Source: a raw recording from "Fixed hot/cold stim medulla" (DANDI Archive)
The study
The authors image neurons in live larval zebrafish by two-photon microscopy while the water flowing past is warmed and cooled, to ask how neurons of the medulla (hindbrain) represent hot and cold. Optical planes were recorded one after another, each during its own run of the same sequence of about 18 min.

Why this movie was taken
It is one plane (index 18) of that collection, from fish 94, 5 days post fertilisation, nac -/-; Elavl3-H2B:GCaMP6s. The indicator sits in neuronal nuclei: each small spot is a nucleus, brighter when its neuron is active. The field can include neighbouring regions. One grey panel, 0-1068 s, 171 frames, each a 6.3 s average of 15 raw frames, so faster changes are blurred. Pixel 0.893 µm; smoothed, fixed contrast, no motion or bleaching correction; the focal plane can drift, fine speckle is photon noise, and the picture may be rotated or mirrored. Approximate water temperature: 24.6 °C until 33 s; 19.1 at 81 s; 24.7 at 108-139 s; 29.7 at 164 s; 28.2 at 196 s; 32.6 near 225 s; 30.6 at 330 s; 18.7 at 421-502 s; 24.6 at 546-629 s; 31.1 at 664-737 s; 25.5 at 813 s; 24.2 at 873 s; 18.6 at 931-973 s; 27.7 at 1012-1030 s; 25.1 at 1054 s; 28.0 at 1068 s.

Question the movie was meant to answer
Does the fluorescence of nuclei in this plane change with water temperature, and if so which nuclei, where and when?

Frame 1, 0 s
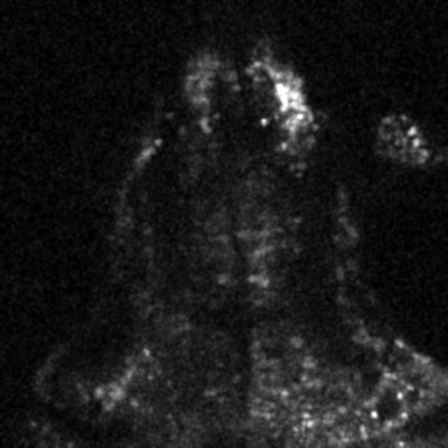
This is the brain of a living 5-day-old zebrafish larva, in which almost every neuron carries GCaMP6s in its nucleus. When a neuron fires, calcium enters the cell and spreads into the nucleus, so the signal follows firing with a lag and decays over seconds. In other larval studies, trigeminal sensory neurons detect skin temperature and pass it to the hindbrain, where separate neurons report level or change and help shape swimming. Cooling and warming the water will test which nuclei here follow cold, heat or the transitions.

The plane shows two packed lobes of nuclei flanking the midline at the narrow end, sparse midline clusters, thin strips along the lateral edges, and a broad field of nuclei at the wide end. If the taper marks the tail direction, the lobes lie in caudal medulla, and the separate oval cluster beside them is probably a cranial sensory ganglion; the frame cannot confirm either.

The fish is at baseline, 24.6 °C. One lobe and the same side of the wide region are much brighter than their partners. This could reflect a tilted plane, unequal expression or ongoing activity, so a single frame cannot call these neurons active. Only changes in the same nuclei, repeated with temperature, would show thermal responses.

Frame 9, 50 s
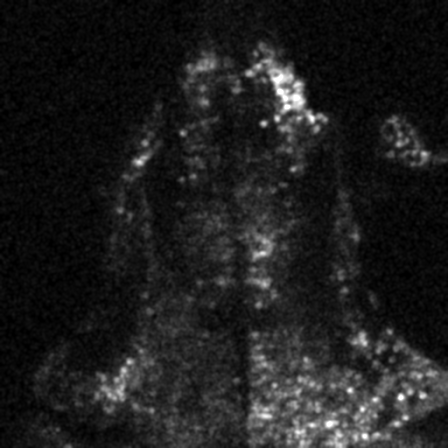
The midline neurons give the first sign of a cold response, after an unsettled start. During the first 25 s, while the water was still at 24.6 °C, nuclei appeared beside the dimmer lobe and along the adjacent lateral strip, the brighter lobe lost part of its wide-end border, and the oval cluster changed outline. Different cells entering and leaving together at constant temperature fits the brain settling through the focal plane better than neurons switching on. The midline bar on the brighter side also lost almost half its signal between 6 and 31 s, for which drift or fading activity could account.

From about 31 s the same nuclei can be followed as cooling begins, to roughly 22-23 °C by 50 s if the fall is steady. Over this stretch the bar doubles, and its partner across the midline and the lateral edge of the wide region each rise by about half. These are probably early cold-driven neurons, since nuclear calcium lags firing, but the bar only slightly exceeds its own level at 6 s, so spontaneous activity remains possible. A true cold response should strengthen toward 19 °C and reverse on rewarming.

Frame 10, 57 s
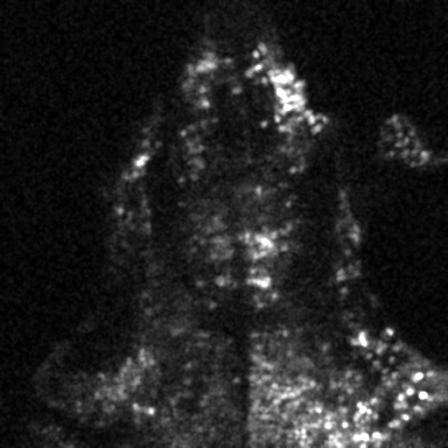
As the water cools through roughly 22 °C, the midline clusters brighten further where they stand: the bar on the brighter side nearly doubles within one 6 s step and its partner across the midline gains about half. The lateral edge of the wide region also brightens in place by about 40%. Matched gains on both sides of the midline would suit hindbrain neurons driven by cooling, probably through relayed trigeminal input, and nuclear calcium accumulating over seconds would make the signal build gradually.

The tissue largely holds still while this happens. The nuclei of the oval cluster, the borders of both lobes and the lateral strips keep their arrangement, which a marked change of focus would have disturbed. The wide region changes more: on its dimmer side a crisp group of nuclei blurs while a separate pair sharpens nearby, and on the brighter side many nuclei brighten unequally. That could be a small, uneven shift, or neurons there joining the response to different degrees. The midline clusters remain the better cold candidates, but rewarming must test them.

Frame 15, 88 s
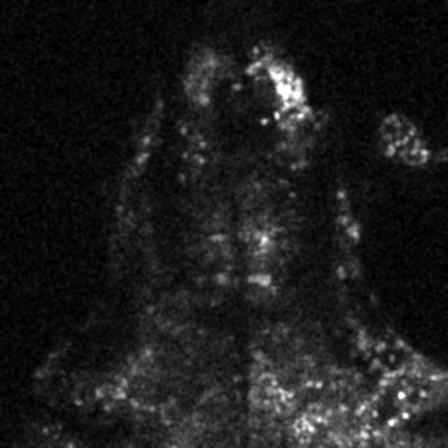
The midline neurons are close to their maximum by 57 s but have not quite stopped responding as the water falls to about 19 °C. The bar on the brighter side gains only about a tenth more by 82 s, though its brightest nuclei reach the display limit, while its weaker partner gains more than a third. Both dip at 69 s along with much of the tissue. A response that nears saturation, or one driven partly by cooling rate, could rise this way.

By 88 s, with rewarming just begun and the water only about a degree warmer, the bar, its partner and the lateral edge of the wide region each lose about 40% within one 6 s step. They fade in place: the bar keeps its outline, and the oval cluster keeps its nuclei and nearly all of its signal. Loss of cold drive, with nuclear calcium clearing over seconds, is therefore the better explanation, and this is the reversal on warming that a cold response predicts. The bright lobe dims less and the outer nuclei at its border fade, so a slight focal shift may add to it.

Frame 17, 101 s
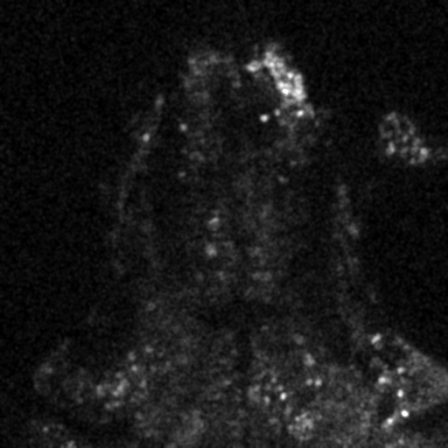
The midline neurons lose most of their signal as the water rewarms from roughly 20 to 23 °C. By 94 s the bar on one side has only a third of its 82 s signal, yet its dim outline still lies in the same place; by 101 s it is down to a fifth, and its partner across the midline has lost two thirds. Loss of cold drive, followed by slow clearance of nuclear calcium, fits this time course.

The brain also starts to move now, sliding about 2 µm along its long axis between 88 and 101 s. The lateral strips lose most of their distinct nuclei, the brighter lobe changes texture, and the wide region on the same side becomes a dim field with a few newly crisp nuclei. A close pair there and an isolated nucleus beside the brighter lobe stay recognisable, so the shift is small or uneven, and it follows most of the midline fade.

By 101 s, two nuclei stand out near the midline on the dimmer side and another at the wide region's lateral edge. They could be warming-driven neurons, or cells newly in focus. Because temperature itself can move the preparation, timing alone cannot separate these; the same nuclei must respond while their neighbours hold still.

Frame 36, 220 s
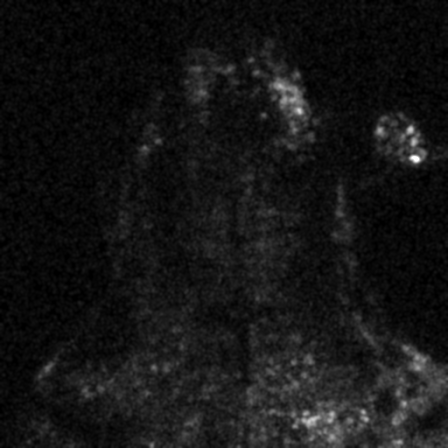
The first strong warming, from 24.7 to about 30 °C, coincides with a gain in many wide-region nuclei. Some wide-end nuclei had already brightened by 132 s in steady water, but between 138 and 163 s more discrete nuclei light up on the brighter side, with a few beside the midline. Most have faded by 182 s as the water cools slightly, and wide-end nuclei in a similar arrangement light up again at 214-220 s, near 32 °C. Neurons driven by heating could do this, but the bright lobe dims and changes shape, and its opposite wide region fades, so the tissue probably moves through focus with temperature.

The oval cluster holds a stronger candidate. The nucleus on its edge facing the brain brightens from 151 to 170 s, fades by 188-201 s while the cluster keeps its round outline, and brightens again at 214-226 s as heating resumes; a second nucleus flares at 220 s. If this is a sensory ganglion, these could be rapidly adapting heat-sensing afferents.

The midline pair noted at 101 s peaks at 113 s, as warming ends, and is gone by 126 s in steady water. It returns at 144-151 s, as heating resumes through about 26-27 °C, then vanishes by 163 s. That suits neurons driven by brief warming rather than by heat, though the tissue slides to a similar position both times.

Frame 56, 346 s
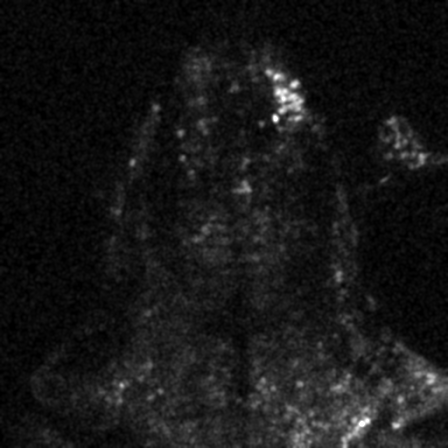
The neurons show no shared, sustained response to heat. With the water probably near 31-32 °C, the oval cluster's brightest nucleus and its brain-facing heat candidate both lose their signal by 239 s while the cluster stays round, so neither is a steady heat reporter; rapid adaptation would explain this. Two neighbouring wide-region nuclei burst together at 239-251 s and again at 289-295 s, silent in between, as coupled neurons active in bouts in hot water might. The rest of the wide-end group is replaced by other nuclei, including a bright pair that persists to 283 s, and a midline cluster appears by 239 s and stays. The lobe keeps recognisable nuclei from 239 to 302 s, with little net gain.

The bright lobe then changes: its nuclei sharpen and brighten by 327 s and more by 346 s, most clearly one at its medial edge, while an isolated neighbour fades slightly. These could be neurons driven as heat declines, but the rise starts before the main cooling. New nuclei also appear beside the dimmer lobe and along its lateral strip, while the oval cluster changes outline, so another focal shift probably contributes. Deeper cooling will test the lobe.

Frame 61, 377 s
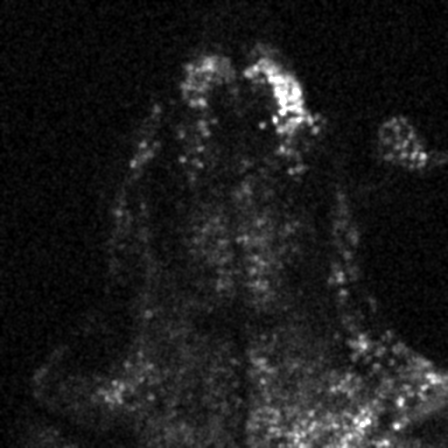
Both lobes and the midline neurons gain signal as the water cools from about 28-29 to 24-25 °C, if the fall is steady. Little changes until 358 s. From 364 s the dimmer lobe emerges from haze as packed nuclei and more than doubles by 377 s, and its bright partner gains about three quarters and extends toward the midline. The midline bar and its partner across the midline rise nearly threefold from their low level in heat, and the lateral edge of the wide region doubles. Neurons driven by cooling, or released from heat-dependent inhibition, could produce such a bilateral rise, with nuclear calcium adding a few seconds' lag.

The brain does not slide measurably during this rise, and recognisable lobe nuclei hold their places, so activity is the likelier main cause. Some return toward the starting focal plane may add to it, because two packed lobes were also present at baseline, the oval cluster's pattern changes gradually and the triangular midline cluster blurs away.

The lobe's medial-edge nucleus, a candidate at 346 s, stays in place near its maximum without brightening further. Lobe neurons that report cold should keep gaining toward 19 °C, or hold their signal there, while their neighbours stay in focus.

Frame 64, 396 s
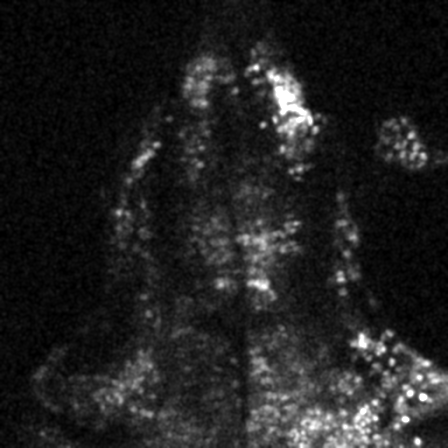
The midline neurons keep gaining signal during this second cooling, here from about 24.5 to 22 °C if the fall is steady. On the brighter side the compact bar beside the midline brightens at every step and nearly triples between 377 and 396 s, its weaker partner across the midline nearly doubles, and nuclei lateral to it emerge. This resembles the paired rise near 22 °C in the first cooling, which strengthens the case for hindbrain neurons driven by cooling, probably through relayed trigeminal input. Nuclei at the lateral edge of the wide region also brighten steadily in place, by about three quarters.

Focus is a weaker rival here, because the tissue barely slides and the bar, the strips and most oval-cluster nuclei stay put; several oval-cluster nuclei brighten as well, as cold-sensitive afferents might. Still, very bright round nuclei appear farther out and the midline seam sharpens, so a small shift may contribute. The lobes no longer join in: they stay level while the dimmer one softens and the brighter one loses its medial arc. That weakens them as reporters of cold level. The coming hold near 19 °C should separate a response to cold level from one to falling temperature.

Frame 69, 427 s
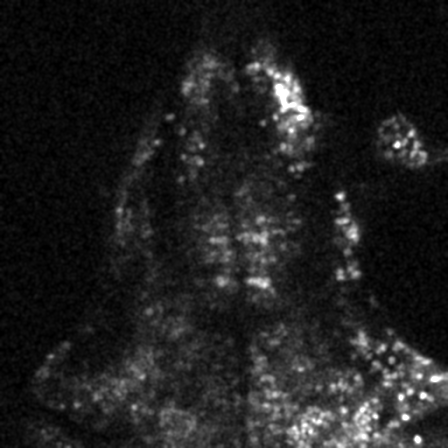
The midline response peaks and starts to fall before the cold hold begins. The bar on the brighter side rises for one more step to a maximum at about 402 s, near 21 °C if the fall is steady, then loses almost 30% by 427 s, and its partner about a quarter, although the water went on cooling to 18.7 °C. Neurons that report cold level would not decline in deepening cold, so these cells probably adapt, or follow a cooling rate that is already slowing. The lateral-edge cluster of the wide region behaves the same way more strongly, losing nearly half its signal after 402 s.

Other candidates respond later. The brighter-side lateral strip gains to a maximum near 421 s, including a nucleus at its narrow end that emerges from 402-408 s and is brightest at 421-427 s, while the opposite strip loses its bright segment. One oval-cluster nucleus stands out from 415 s and stays bright, as a cold-sensitive afferent might if this is a sensory ganglion. Opposite changes in the two strips, shifting texture in the wide region and a slow slide of the tissue show that some drift runs underneath, but most nuclei hold their relative places.

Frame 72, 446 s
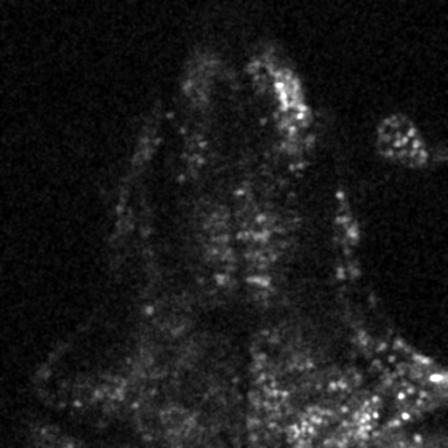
During the steady hold at about 18.7 °C, many neurons lose signal although the water stays cold. The midline bar falls by a third and its partner by a quarter, mostly between 427 and 440 s, which leaves the bar at about half its 402 s peak, still clearly visible. Both lobes, the brighter-side lateral strip and much of the wide region also fade, with recognisable nuclei in place. Neurons excited by falling temperature, or adapting to cold, would decline like this as nuclear calcium clears over seconds, so the pair now looks less like a reporter of cold level.

Because the strip, lobe and oval-cluster nuclei keep their pattern while they dim, loss of focus is unlikely to be the main cause. A drop in overall brain activity, such as the end of cold-triggered arousal, fits as well as thermal adaptation, and the fade is too quick to be mainly bleaching. The oval cluster's bright nucleus falls back toward its neighbours by 440-446 s, so it does not report cold steadily.

The changes are not uniform: a lateral-edge nucleus of the wide region stays very bright, while one nucleus beside the midline and another on the dimmer side become clearer. These are possible sustained cold neurons, but could be newly in focus.

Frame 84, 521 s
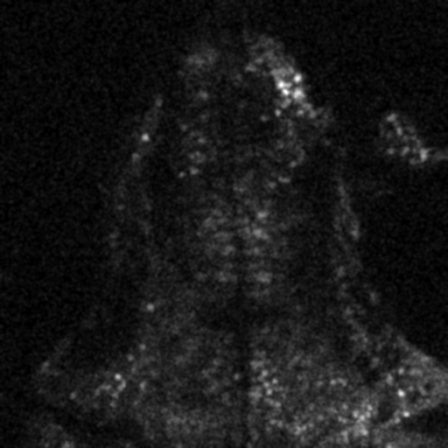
The midline pair outlasts the cold hold. After its early dip, the brighter-side group stays visible to about 509 s, and both sides are fainter by 521 s, with the water back to roughly 21 °C. That softens my 446 s reading: some neurons here may keep firing while it is cold and lose drive on rewarming. However, the group changes from a bar to a rounder spot, and neighbouring midline nuclei and the lateral strip also fade at 521 s, so focus may contribute.

Most other changes occur by about 484 s, in steady 18.7 °C water, as the brighter lobe's nuclei are rearranged, its strip loses distinct nuclei and the oval cluster loses part of its outline. Slow drift through the tissue explains this better than thermal responses.

Of the sustained-cold candidates, the lateral-edge nucleus loses its brightness by 459 s and the one beside the midline fades by about 484 s. The isolated dimmer-side nucleus persists, but without a clear drop on rewarming. A strip nucleus on that side emerges by 484 s and stays, probably newly in focus.

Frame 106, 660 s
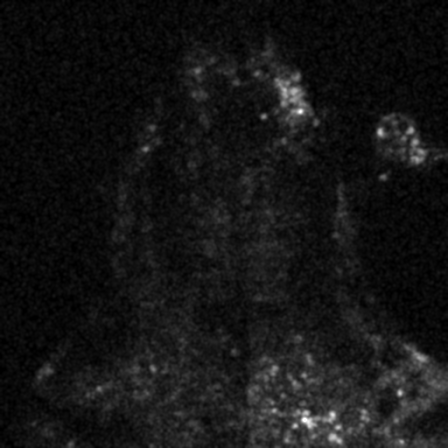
The midline pair loses its signal as rewarming finishes: both sides have sunk into haze by 547 s, at 24.6 °C, and stay low. This fits neurons losing cold drive, though the neighbouring midline group fades too, and a new cluster nearer the lobes appears, so focus also changed. The isolated dimmer-side nucleus fades by 565 s, keeping it a weak sustained-cold candidate.

Through steady 24.6 °C, to about 629 s, the brighter lobe and new midline cluster stay recognisable with only modest fluctuation. The nucleus beside the lobe varies without a temperature change, so spontaneous activity or small movements are enough to explain it.

As the water warms toward 31 °C, a wide-end group on the brighter side lights up strongly from 647 to 660 s, in much the same arrangement as at 163 and 214 s. The oval cluster's brain-facing nucleus brightens with it, as it did in both earlier heatings, and is now the best candidate for a heat-driven afferent. However, the oval cluster rounds out, the lobe's nuclei rearrange and the midline cluster vanishes, so heating has probably shifted the plane again, perhaps to a similar depth. The two dimmer-side midline nuclei that lit at 101-113 and 144-151 s stay dark through this rewarming and heating, which weakens them as general warmth or warming sensors.

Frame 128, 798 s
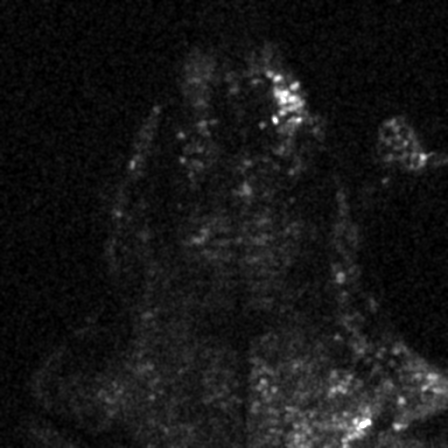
The neurons that lit up during heating do not stay bright in hot water. By 685 s, with the water held near 31 °C, the wide-end group has largely faded beside a different, persistent bright patch. The oval cluster's brain-facing nucleus holds to 672 s, then falls to less than half by 691-697 s while the cluster keeps its round outline, as a rapidly adapting heat neuron would.

Two wide-region nuclei flash together at 697-710 s while nearby nuclei hold their places, so these are probably true bursts of activity. They lie where two nuclei burst at 239-251 and 289-295 s, each time in water above 31 °C and long after heating ended. They may be linked neurons whose bouts depend on heat, or cells that only lie in focus when it is hot.

As the water cools from 31 to probably 26-27 °C, the brighter lobe gains from 754 s and strongly by 798 s, including a medial-edge nucleus, while its isolated neighbour dims near 773 s and partly returns. A nucleus at the oval cluster's outer tip also brightens by 798 s. This repeats the 327-346 s lobe pattern, strengthening the case for neurons driven by cooling or released from heat-dependent inhibition. Yet the dimmer lobe blurs, nuclei emerge beside it, and the oval cluster changes shape, so the same focal return may be repeating too. The brighter-side strip nucleus emerges by 729 s, before cooling begins.

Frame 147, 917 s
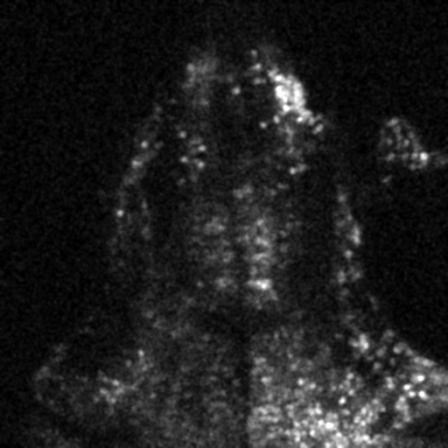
Many hindbrain neurons gain signal together late in the third cooling. From 798 to 880 s, as the water settles from about 26-27 to 24 °C, little happens beyond a mild dip near 854 s. The brighter lobe softens by then but keeps its nuclei, so it does not simply mark falling temperature. By 898 s, near 22 °C if the fall is steady, the change is still small. By 917 s, near 20 °C, two columns flank the midline, ending in a bright bar, more than four times brighter than at 898 s, with a weaker partner that has more than tripled, while the wide region, both lateral strips and the brighter lobe also rise.

This third bilateral midline rise is the best evidence so far for cooling-driven neurons, probably fed by relayed trigeminal input. The oval cluster keeps its outline, and nuclei beside the lobes and in the strips hold position, so a large focal shift is less likely than before. Within it, the nucleus at the outer tip flares at 804-810 and 836 s, then climbs from 861 s and doubles by 917 s, as a cold-driven afferent would if this is a sensory ganglion. Newly visible wide-region nuclei still allow a small or uneven shift. So widespread a gain could also reflect arousal or swimming-related activity triggered by cold; the coming hold will test its persistence.

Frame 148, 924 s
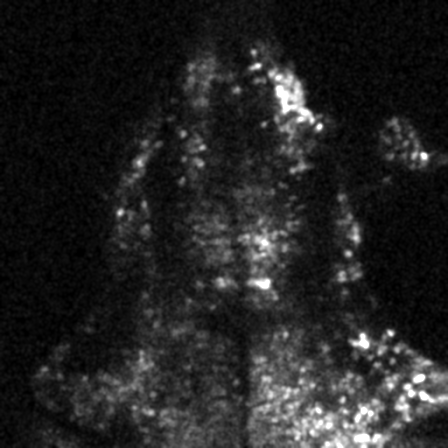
The cooling response of the hindbrain grows further as the water nears its coldest, about 19-20 °C if the fall is steady. In one 6 s step the bar beside the midline gains almost half and its partner across the midline more than half, in place, while the column on the brighter side gains nuclei and spreads laterally. In the first cooling this pair was near its maximum by 22 °C and in the second it peaked near 21 °C, so the gain does not follow one fixed temperature; cooling rate or recent heat may set its timing. The peak reached is similar each time.

The compact cluster at the lateral edge of the wide region brightens by two thirds in place, as do nuclei farther out. This region rose in both earlier coolings, so it too is a recurring cooling candidate, probably on relayed trigeminal input. The nucleus at the outer tip of the oval cluster also reaches its brightest level so far.

The gain is not universal: most other oval-cluster nuclei change little, some nuclei in the dimmer-side strip and beside the bright lobe fade, and texture in the wide region is rearranged. The lobe, the brighter-side strip and the oval cluster keep their patterns, so a small focal shift may contribute but does not explain the matched midline rise.

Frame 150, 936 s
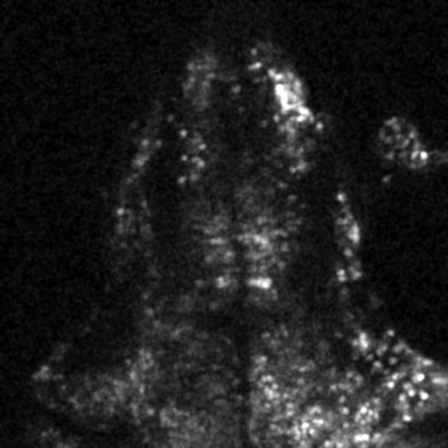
The cooling response begins to fall as soon as the water stops cooling, at about 18.6 °C from 931 s. The column on the brighter side of the midline and the compact lateral-edge cluster of the wide region slip little by 930 s, then lose about a quarter or more by 936 s, in place. The midline bar and its partner have lost only 15-20% of their peak. The second cooling also gave way early, which favours neurons driven by falling temperature, or adapting to cold, over a pure readout of cold level. The bar may carry a more lasting component.

This pace suits nuclear calcium clearing after firing drops: a nuclear GCaMP3 in cultured neurons halves in about 2 s (PMC4244806), and the fall here is slower. Focus contributes little, because the lobe, the strip and the oval cluster keep their patterns, although crisp nuclei appear near the midline in the wide region and the dimmer-side strip fades. The brighter-side strip largely holds, and its narrow-end nucleus brightens, as it did entering the second hold, so it responds late, once the water is coldest. The nucleus at the oval cluster's outer tip also stays near its peak.

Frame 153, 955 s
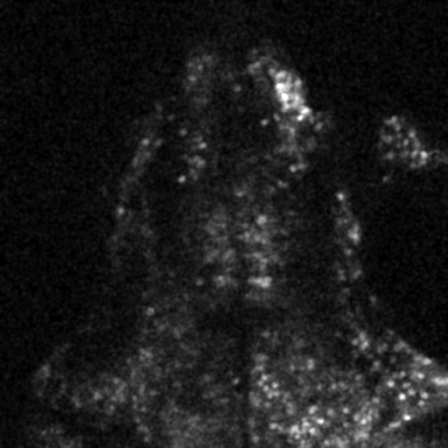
The hindbrain's cooling response keeps declining while the water stays near 18.6 °C, so many of these neurons do not simply report cold level. Nuclei far out in the wide region and the compact lateral-edge cluster lose most by 942 s and then change little. The pair at the wide end of the brighter-side strip fades step by step to 955 s, in place. The bar beside the midline also falls at every step, losing more than a third of its 936 s signal, and its weaker partner about as much; both remain clearly visible, at about half their peak, as in the second hold. Neurons driven by falling temperature, or adapting at different rates, would behave this way as nuclear calcium clears, with a lasting component in the bar.

The strip's narrow-end nucleus fades only slightly, so it may adapt more slowly, while the nucleus at the oval cluster's outer tip loses about a third. By 955 s the oval cluster has lost part of its outline and a crisp nucleus stands out in the midline column, so slow focal drift probably adds to the fading, again as in the second hold.

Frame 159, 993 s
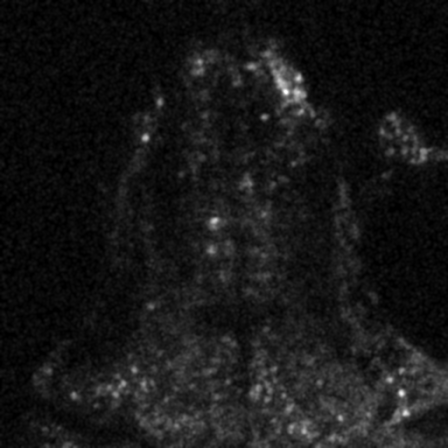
The midline bar keeps its signal through the rest of the cold hold, then loses it on rewarming. It even regains about a quarter by 973 s in steady cold, while its partner stays level, so some of these neurons are still being driven after the first adaptation. At 980 s, with the water still near 19 °C, the bar has only begun to slip; it loses about 40% by 986 s, near 20 °C, and both sides sink into haze by 993 s, near 22 °C. This third loss on rewarming supports a lasting cold-driven component, with calcium clearance shaping the fall. The compact lateral-edge cluster and brighter-side strip, including its narrow-end nucleus, fade with it.

As they fade, two nuclei light up beside the midline on the dimmer side by 993 s, after one nucleus in that side's strip and another at its wide region's lateral edge stand out at 986 s. A similar midline pair appeared in the first rewarming and again at 144-151 s, each time in rapid warming through about 22-27 °C, so they could be neurons driven by rapid warming rather than warmth. However, the bright lobe narrows, the dimmer one sharpens at its tip and the tissue slides by about as much as before, so a repeated focal shift remains a strong rival. The slower rewarming at 521-547 s moved the tissue as far without lighting the pair, which argues somewhat for activity.

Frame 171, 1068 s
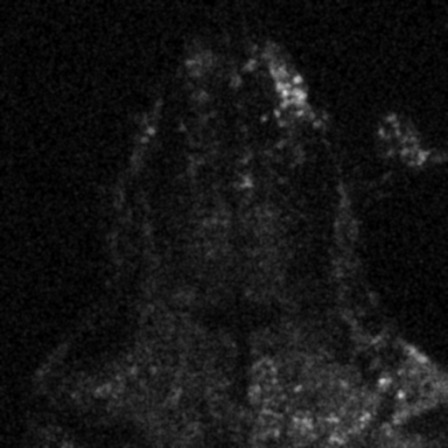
The neurons answer this smaller warm-cool-warm swing only locally. The midline pair lit at 993 s is lost by 1005 s, while warming continues toward 27.7 °C, and does not return on reheating, so it remains a weak warming-rate candidate. The oval cluster's brain-facing nucleus flares to a peak at 1005 s, fades by 1030 s although the water stays near 27.8 °C, and starts to recover at 1068 s. It did the same in all three earlier heatings, as a rapidly adapting heat afferent would, though the cluster's outline also narrows by 1030 s.

The bright lobe's isolated nucleus, bright at 999-1011 s, is already faint by 1030 s, before cooling begins. As the water then cools toward 25.1 °C, the medial-edge nucleus brightens by 1043-1055 s and fades again with warming at 1068 s, while its neighbour returns only slightly. The medial-edge gain repeats the 346 and 798 s patterns, as a cooling response would, but the tissue moves back and forth with the temperature, so focal movement is an equal rival.

The midline bar stays silent through this mild cooling, consistent with its earlier rises at or below about 24.5 °C. It remains this plane's best cold-driven candidate, with a transient and a lasting component.

